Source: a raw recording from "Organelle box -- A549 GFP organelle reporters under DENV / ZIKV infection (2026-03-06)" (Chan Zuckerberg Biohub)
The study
Live A549 human lung adenocarcinoma cells, each well carrying one GFP-tagged organelle marker, were imaged in 3D every 6 hours in two uninfected wells, a Dengue-infected well and a Zika-infected well.

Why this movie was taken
It is one of 9 fields filmed with this marker in the Zika well (D3); comparison fields come from uninfected wells A3 and B3 and Dengue well C3. The collection allows organelle markers to be compared across conditions; this field was not chosen for what it shows. Left panel: GFP-tagged VPS35, a marker for retromer/endosomes, as the archive's maximum projection, which may not span the whole cell depth (reduced in size, gamma 0.7, fixed contrast; the brightest parts can saturate). Right panel: label-free phase of the same field, one plane. Spinning-disk confocal, 0.353 µm per pixel. There are only 4 frames, at 0, 6, 12 and 18 h after the first; filming began a few hours after virus was added, dose not given. No channel reports which cells are infected. Cells can move, divide or detach unseen between frames. No bleaching, drift or focus correction was added; fields of one well may overlap and are not independent replicates.

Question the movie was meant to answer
Do the distribution and brightness of VPS35-GFP, or the shape and number of the cells, change over 18 h in a Zika-exposed well, and does any change differ from that in uninfected wells?

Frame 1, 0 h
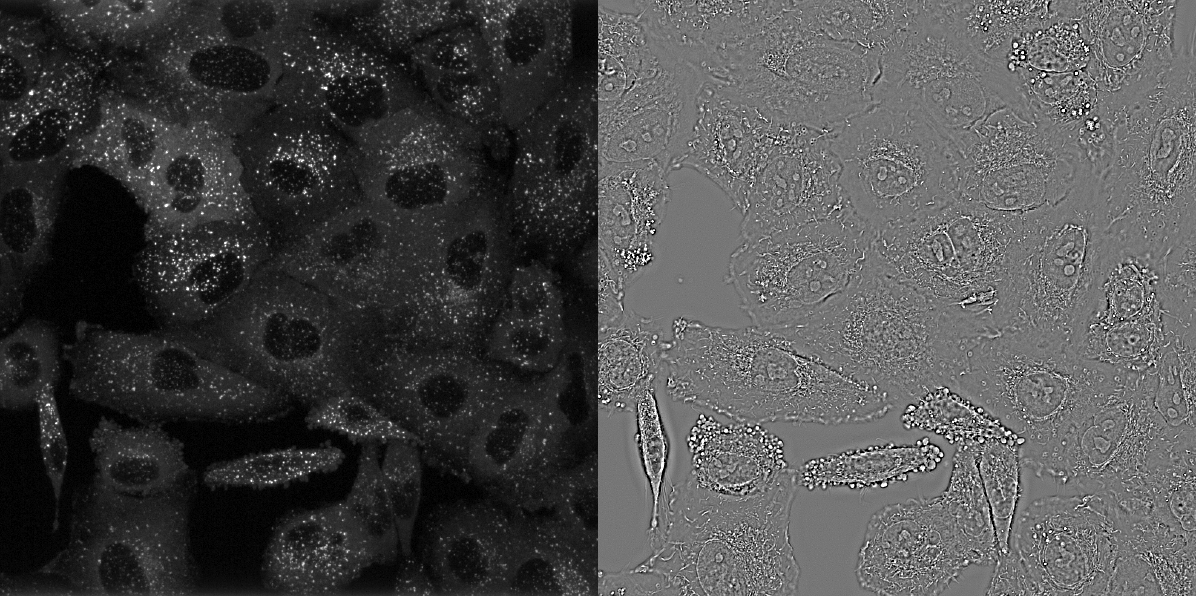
These A549 lung carcinoma cells sort endosomal cargo with retromer, a VPS35-VPS26-VPS29 complex that in other work is recruited from the cytosol to endosomes, partly by Rab7 and SNX3, and returns receptors to the Golgi or plasma membrane instead of leaving them to lysosomes. Zika virus is known to enter by endocytosis, fuse from acidified endosomes and then replicate on ER membranes. The experiment therefore asks whether endosome organisation, or the cells themselves, change as infection could progress.

Retromer is now split between a membrane-bound and a soluble pool: VPS35-GFP marks many discrete puncta over a dim cytosolic haze that the nuclei largely exclude, and the few spots over nuclei probably lie on endosomes above or below them. Cells differ widely. Some gather large, bright endosomes beside the nucleus, while spread neighbours hold small, scattered ones, perhaps reflecting expression level, cell thickness or endosomal state.

Most cells are flat and adherent in a nearly closed sheet, but several are narrow or retracted, and some of these are covered in blebs, seen in phase and faintly in the VPS35 haze. Blebbing could reflect contractility, stress or early death. With virus already present for hours and no infection reporter, this frame is not a pre-infection baseline, and the blebbing cannot be assigned to Zika.

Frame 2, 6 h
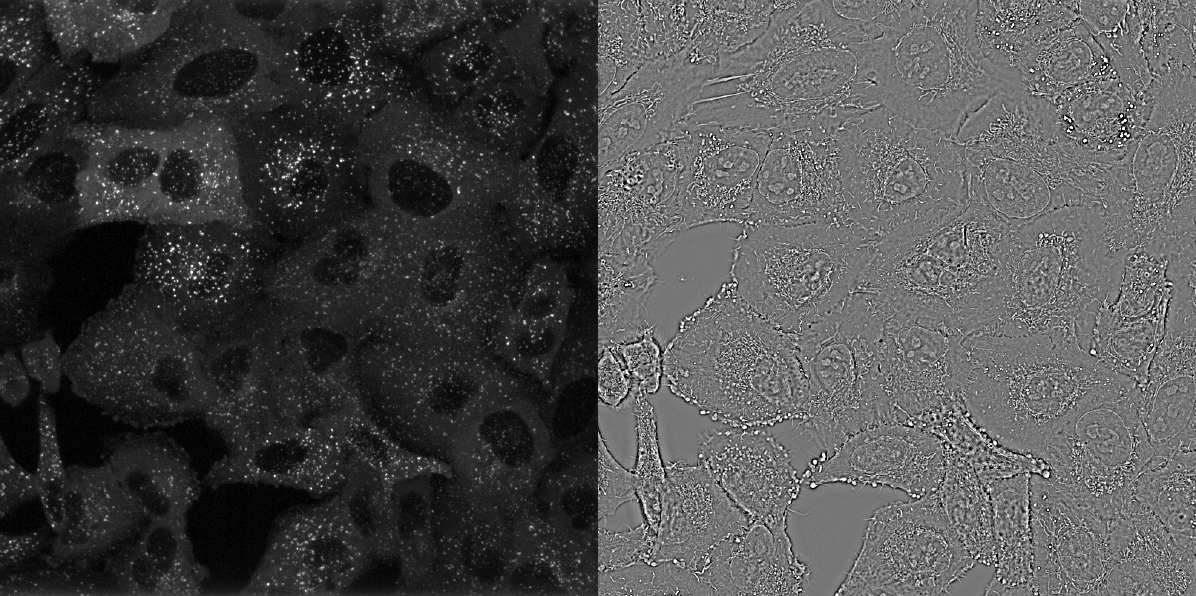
The cells are mostly spreading and rearranging, with no field-wide change in their endosomes; bare substrate falls from about 8% to 4% of the field. Beside the left-hand gap, a formerly elongated cell is now a broad fan, its free edge facing open space and its nucleus toward the rear, as expected of a cell advancing into a gap. That edge is beaded with small blebs, so actin-driven protrusion and cortical contractility are probably both at work there.

Where most of the blebbed cells lay, flatter cells now occupy the space, but the change is incomplete: a spindle cell at the left and a retracted cell in the lower group remain narrow, and blebs persist along several free margins. If the flatter cells are the same ones, which a 6 h gap cannot prove, their blebbing was reversible contractility or incomplete spreading, making my earlier suggestion of early death less likely for them.

Two small, compact cells with mostly diffuse VPS35 now sit side by side at the left margin, about where one cell lay before. They are possibly daughters of an unseen division, though retraction is an alternative.

Retromer remains punctate. A cell with large, bright endosomes beside the gap and a pair with strong cytosolic VPS35 above it both keep their character, so these differences probably reflect lasting expression levels or cell state. Nothing here isolates a Zika effect.

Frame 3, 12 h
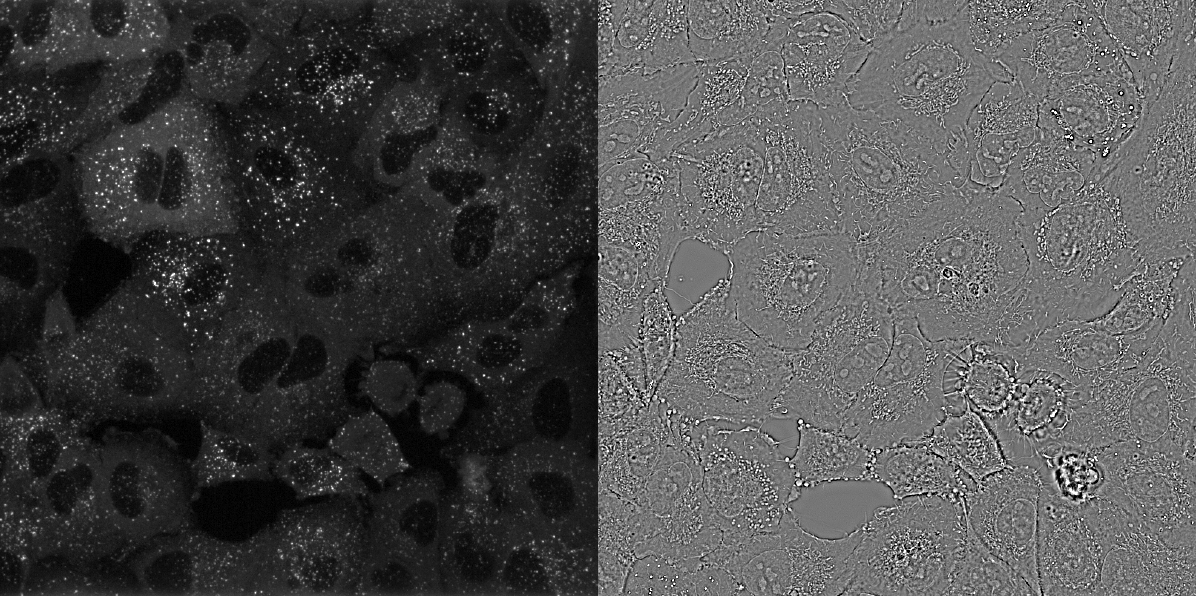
The sheet keeps closing while individual cells turn over. Neighbours have narrowed the left-hand gap, and the fan-shaped cell has lost its rounded, blebbed front where it now borders others, consistent with contact damping protrusion. Blebs remain on cells facing the lower gaps. The two compact cells at the left margin seem to have separated and elongated, which supports the division reading without proving it.

Two rounded cells now sit together right of centre, tethered by spiky retraction fibres. Their VPS35 is mostly haze with few puncta, so they are probably new daughters still respreading; stress rounding remains possible. Nearby, a refractile, clumped body with blurred VPS35 is probably a dying or detaching cell.

The pair with strong cytosolic VPS35 has drawn its nuclei together, from about 17 to 8 µm between centres, so that they now press against each other as elongated neighbours. A fine line still separates them.

Elsewhere retromer stays punctate. In the large-endosome cell some puncta form a tight patch beside the nucleus, but others are spread below it, and the population as a whole is no more clustered than before. A central cell shows vacuole-like bodies in phase without obvious VPS35 rims. Zika can cause ER-derived vacuolation in other work [PMC6971992], but so can ordinary stress, and one cell cannot decide.

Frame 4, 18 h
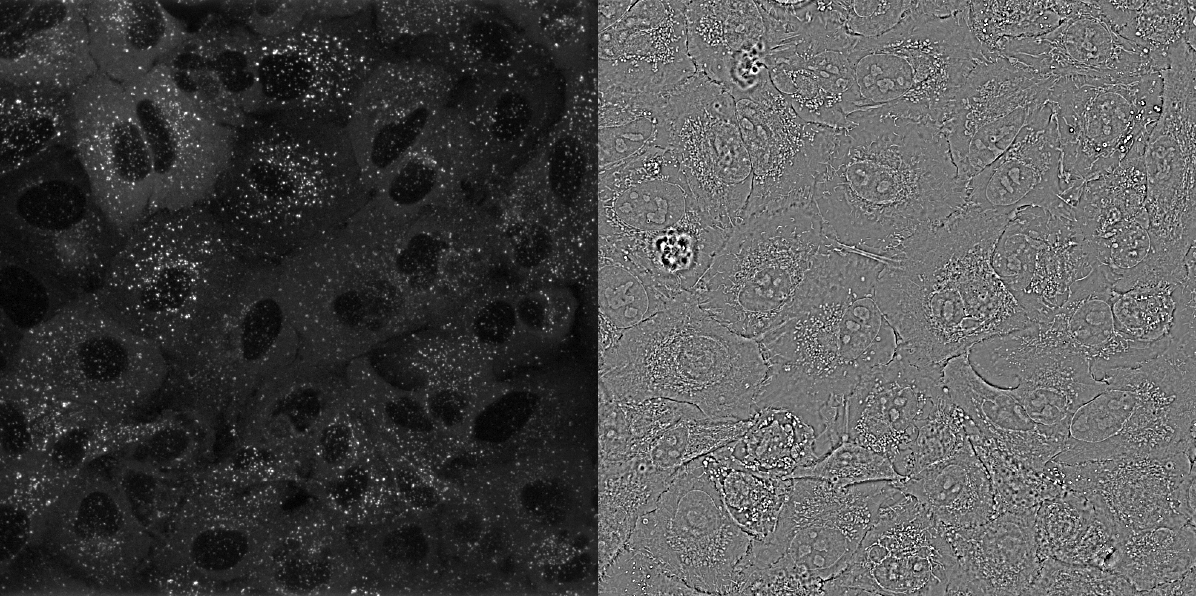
The sheet has now closed: neighbours have advanced into both the left-hand gap and the lower gaps, where small, partly overlapping cells crowd together, a few still beaded at their margins. Migration and spreading must contribute, and division probably does too, since roughly 44 nuclei can be counted against about 36 at 0 h. Where the two rounded cells sat, two flat cells with adjacent nuclei and punctate VPS35 now lie. If they are the same cells, this favours respreading daughters over stress rounding.

Cell loss is still sporadic. The refractile body has gone from its earlier place, and two others lie at the upper left, one with only a blurred VPS35 glow, probably dead or detaching cells resting on the sheet; a smaller refractile fleck lies at the lower right.

The pair with strong cytosolic VPS35 still has closely apposed nuclei, and a cell boundary now runs between them and beyond, so these are probably two cells rather than one binucleate cell.

In the large-endosome cell, puncta lie around and over the nucleus, whereas at 0 h they sat almost wholly on the side facing the gap. That one-sidedness eased as the gap closed, perhaps because the cell lost its free edge, although focus may affect the puncta over the nucleus. The central vacuole-like bodies are no longer evident, weakening a progressive Zika-vacuolation reading. Over 18 h, retromer stays on discrete endosomes; attributing any subtler shift to Zika requires the uninfected wells.

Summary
Retromer cycles between cytosol and endosomes, where in other work it retrieves receptors before they reach lysosomes. VPS35-GFP shows both pools in every frame: discrete puncta over a haze that nuclei largely exclude. At 0 h the A549 sheet had gaps, about 8% of the field, and several narrow or retracted cells were covered in blebs. By 6 h flatter cells occupied most of those places, and a fan-shaped cell advanced a bleb-beaded edge into open space. By 12 h the gaps had shrunk to about 1%, two rounded cells with mostly diffuse VPS35 sat together, and a refractile body suggested a dying or detaching cell. By 18 h the gaps had closed through spreading and migration, probably helped by division; two flat cells lay where the rounded pair had been, and two refractile bodies and a smaller fleck were present. One large-endosome cell, followed by its position and appearance, held its puncta mainly on the side facing the gap at 0 h and carried them more evenly around its nucleus by 18 h.

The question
The movie answers this partly. Retromer shows no field-wide clustering, loss or brightening: bright puncta stay at 55 to 60 per 1000 µm² of cell area and the haze is nearly constant, while differences between cells exceed any change over time. The cells do change: they spread, close the gaps and rise from roughly 36 to 44 nuclei, by a hand count. Refractile bodies remain few (12 and 18 h), and no widespread cell death is visible. Three uninfected fields, one from A3 and two from B3, behave alike: 55 to 65 puncta per 1000 µm², similar haze, shrinking gaps, and blebbed cells. They began sparser (27 to 37% bare against 8%), so closure rates cannot be compared fairly. No Zika effect on retromer or cell shape is therefore apparent, but these few fields could not reveal a small one. Without an infection reporter, absence of effect cannot be separated from few infected cells, nor is there a pre-infection baseline.

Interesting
1. Whole-cell blebbing is common at 0 h and rarer at 6 h, although blebs persist on free edges. Uninfected fields contain strongly blebbed cells too, up to 18 h, so virus is not needed; handling, incomplete spreading or contractility at free edges could explain it. I am fairly sure of the decline, unsure of its cause. Score blebbed cells across all fields of A3, B3, C3 and D3, then image every few minutes, with and without a ROCK inhibitor.

2. The rounded pair at 12 h has mostly diffuse VPS35, as does a rounded cell in an uninfected A3 field at 12 h, so the appearance probably goes with rounding or division rather than Zika. Retromer may leave endosomes around division, or rounding may hide puncta outside the projection. Confidence in the mechanism is low. Image full-depth stacks through mitosis with a DNA dye and an independent endosome marker such as EEA1 or Rab7.

3. Two adjacent nuclei at upper left share similarly strong VPS35 haze in all frames, whereas the nearby large-endosome cell differs. Their centres close from about 18 µm at 0 h to 8 to 10 µm at 12 and 18 h, yet phase suggests a boundary between them from 6 h on, so they are probably sister cells sharing one expression state rather than one binucleate cell. Confidence is moderate that the difference persists, low for inheritance. Test with a membrane marker, lineage tracking and single-cell punctum-to-haze ratios.

